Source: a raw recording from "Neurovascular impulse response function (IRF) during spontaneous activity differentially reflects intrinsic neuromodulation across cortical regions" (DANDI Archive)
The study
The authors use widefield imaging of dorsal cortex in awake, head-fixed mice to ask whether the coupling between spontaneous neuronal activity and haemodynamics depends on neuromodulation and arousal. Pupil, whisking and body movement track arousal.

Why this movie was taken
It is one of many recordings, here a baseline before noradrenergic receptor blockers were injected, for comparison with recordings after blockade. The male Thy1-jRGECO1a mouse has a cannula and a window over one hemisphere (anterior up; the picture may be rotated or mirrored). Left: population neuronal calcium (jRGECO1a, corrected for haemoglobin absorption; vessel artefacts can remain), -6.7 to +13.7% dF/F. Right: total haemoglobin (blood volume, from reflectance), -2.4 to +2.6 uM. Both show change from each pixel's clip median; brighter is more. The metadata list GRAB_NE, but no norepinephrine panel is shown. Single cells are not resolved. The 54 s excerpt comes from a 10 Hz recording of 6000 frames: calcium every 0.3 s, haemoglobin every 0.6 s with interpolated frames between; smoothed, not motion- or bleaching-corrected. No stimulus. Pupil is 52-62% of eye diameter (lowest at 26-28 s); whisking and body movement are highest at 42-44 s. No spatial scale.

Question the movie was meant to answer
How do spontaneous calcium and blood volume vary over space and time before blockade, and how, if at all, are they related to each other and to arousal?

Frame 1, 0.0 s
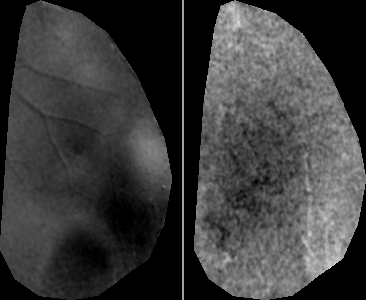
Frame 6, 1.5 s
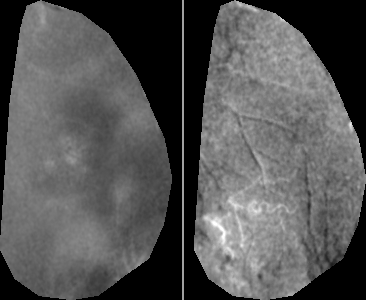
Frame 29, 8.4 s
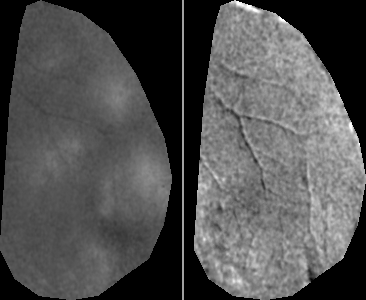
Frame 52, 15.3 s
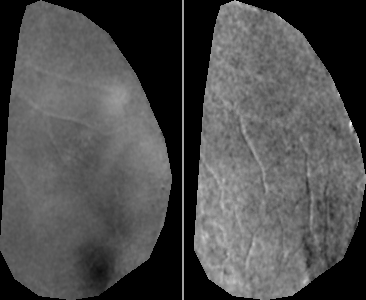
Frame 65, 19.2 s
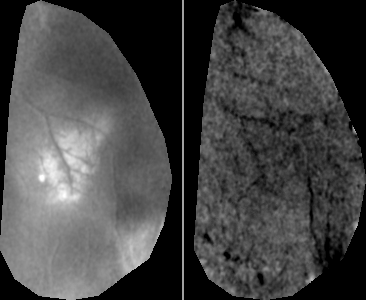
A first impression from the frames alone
Posterior territory is silent when the large lateral population fires: possible cross-modal suppression. Seen: at 0.0, 16.8 and 46.2 s the lateral patch is strongly active while posterior cortex is deeply low; weaker mid- or posterolateral activity accompanies posterior dips at 30.6, 33.9 and 38.4 s. The notes describe the two separately. Inference: whisker or motor-related drive might recruit inhibition of visual cortex, or thalamic drive might switch between modalities. The posterior dip already exists at 45.6 s before the lateral burst of 46.2 s, and occurs at 39.9 s with little lateral activity, so lateral firing is not a sufficient explanation; a shared switch is possible.

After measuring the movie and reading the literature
Brief lateral bursts, visual dips in one mouse
In two short clips of one awake mouse, posterior (probably visual) cortex dipped for an instant during 13 of the 16 sharpest bursts of a side region (probably the whisker area), but the two areas usually rise and fall together, most posterior dips had no such burst, and three other mice did not show it clearly.

The reader noticed that when a lateral patch, probably whisker somatosensory cortex, flares, a round posterior territory, probably visual cortex, is dark. At 16.8, 17.1 and 46.2 s this is plain: lateral +4.3 to +6.6 %, posterior -4.2 to -6.7 %. The first frame is similar but weaker laterally, and 34.8 s is another strong case. The reader's three weaker frames do not support it.

The decisive tests, frame-resolved whisking and eye movements in the full 10 Hz, 10 min recording and manipulation of barrel cortex, cannot be run here. Those that can mostly go against a rule. The two areas rise and fall together (r = +0.34). Of 13 strong lateral frames, posterior is strongly low in 4 and strongly high in 5; of 17 deep posterior frames, lateral is below its median in 11; and at all 19 lateral peaks posterior dips in only 9. A negative relation appears after global-signal removal but not after removing the limb or frontal trace instead, and involves nearly all medial and posterior cortex. This is close to the reader's own refutation criterion.

A narrower coincidence survives without global removal. At the eight sharpest one-frame lateral transients posterior dips in seven, by about 2.5 % relative to neighbouring frames. With the reader's frames left out it holds (six events, p=0.006), as it does in the second baseline clip of this mouse (6 of 8, p<0.01), where retrosplenial cortex dips at least as consistently. It fades as weaker transients are added. It is seen in 2 of 8 events after blockade and in 1, 3 and 3 of 8 in three other mice. I chose this statistic after seeing the traces, so chance remains a serious rival.

Could processing produce it? Median subtraction cannot; clipping only truncates the depth (89% of the disc is at the floor at 46.2 s), and blood volume shows no event-locked change. Taking every third frame can alias a faster rhythm, such as the 5 Hz bouts known in visual and retrosplenial cortex (PMC12894671), and the 54 s excerpt makes event numbers small.

What is seen is a coincidence in one mouse; area identity, cause and direction are untested. Direct inhibition of visual cortex by barrel cortex is known under whisker stimulation (PMC11003985), but here dips occur alone, one precedes a lateral burst, and 0.3 s sampling cannot order events. Shared or independent sources riding on global activity are more economical. The source paper's text could not be found; its record does not mention this. A weak lead, testable in the full recordings.

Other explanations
1. Chance or selection of striking frames, aided by my choosing the transient statistic after seeing the traces (about 30%). For: one mouse, 8 events per clip; effect fades with more events; plain peak definition gives 9 of 19. Against: held-out events and a second movie agree (pooled p about 1e-4, a check, uncorrected for statistics tried).
2. Direct suppression of visual by barrel cortex (about 10%). For: the circuit exists under whisker stimulation (PMC11003985); same-frame disc-shaped dip in main. Against: positive raw correlation, 11 of 17 deep dips with lateral below 0, no clear effect in 3 of 3 other mice; 2 s whisking bins do not track lateral maxima (rho -0.04, p=0.83) but cannot test single frames; 0.3 s sampling cannot order events.
3. Separate visual-retrosplenial rhythm near 5 Hz, aliased by taking every third 10 Hz frame (3.3 Hz) (about 5% alone, may contribute). For: such bouts occur in V1 and retrosplenial but not barrel cortex (PMC12894671). Against: does not predict coincidence.
4. Global-signal-removal artefact: explains much of the negative partial correlation (depends on regressor), not the raw transient coincidence.
5. Motion, illumination, haemoglobin correction or display (<5%). Vessel relief ranks 11th to 82nd percentile at events, though visible at 34.8 s. Blood volume shows no change at the events in either region (z -0.39 to +0.11, inside null), a weak test because it is half interpolated. Median subtraction cannot create a frame-to-neighbour dip; clipping only shallows it. The authors' upstream correction could not be tested.

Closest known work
Nearest: PMC11003985 (opened, passages): whisker stimulation suppresses visually driven V1 activity by barrel-to-V1 feedforward inhibition, abolished by muscimol in barrel cortex. Same: sign and probable area pair. Left as new, if real: a spontaneous, awake, unstimulated coincidence, seen in one mouse, with no causal evidence.
PMC6544434 (opened, passages): sound suppresses V1 in darkness; another modality, evoked.
PMC5883328 (opened, passages): arousal and locomotion affect V1 and barrel cortex with different sign and time course; common-cause analogue over seconds.
PMC12894671 (opened, passages): spontaneous 5 Hz bouts in V1 and retrosplenial but not barrel cortex; matches posterior-medial extent, no lateral coincidence.
PMC5328594 (opened, passages): barrel neurons map to barrel plus motor cortex, the same lateral-frontal pair; no visual dip in passages read.
PMC6086870 (opened, passages): whisker-puff voltage maps with hyperpolarisation in the ipsilateral hemisphere; evoked.
PMC6510533 (opened, no relevant passage) and PMC10943206 (opened, passages; whisker-visual fMRI): neither reports this in what was read.

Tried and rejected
Raw, high-passed and frame-difference correlations: positive or null, never negative. All lateral peaks >1 SD: main 9 of 19 dip, p=0.19. Regressing global, limb, limb plus retrosplenial or frontal signals: sign and size depend on regressor. Lags: after regression negative at the same frame (-0.34) and posterior +0.3 s (-0.22), none later. Local contrast (disc minus ring): -0.14 main, -0.13 rec_16137853, +0.22 blockade; first two inside null, third at its upper edge. Reverse trigger on posterior dips: nothing. Limb, posterolateral and retrosplenial triggers: posterior rises in both baseline clips, so the method detects positive coupling; frontal triggers give a dip in main (-1.1) but not in rec_16137853 (0.01). Seed jitter keeps the sign (-0.80 to -1.23; -0.31 to -1.03). Blood volume at events: nothing. Whisking in 2 s bins: lateral no relation; posterior rho +0.39, p=0.04 uncorrected. ROIs were hand-placed, less certain in other mice. The 10 min recording the reader wanted cannot be opened; only 54 s clips.

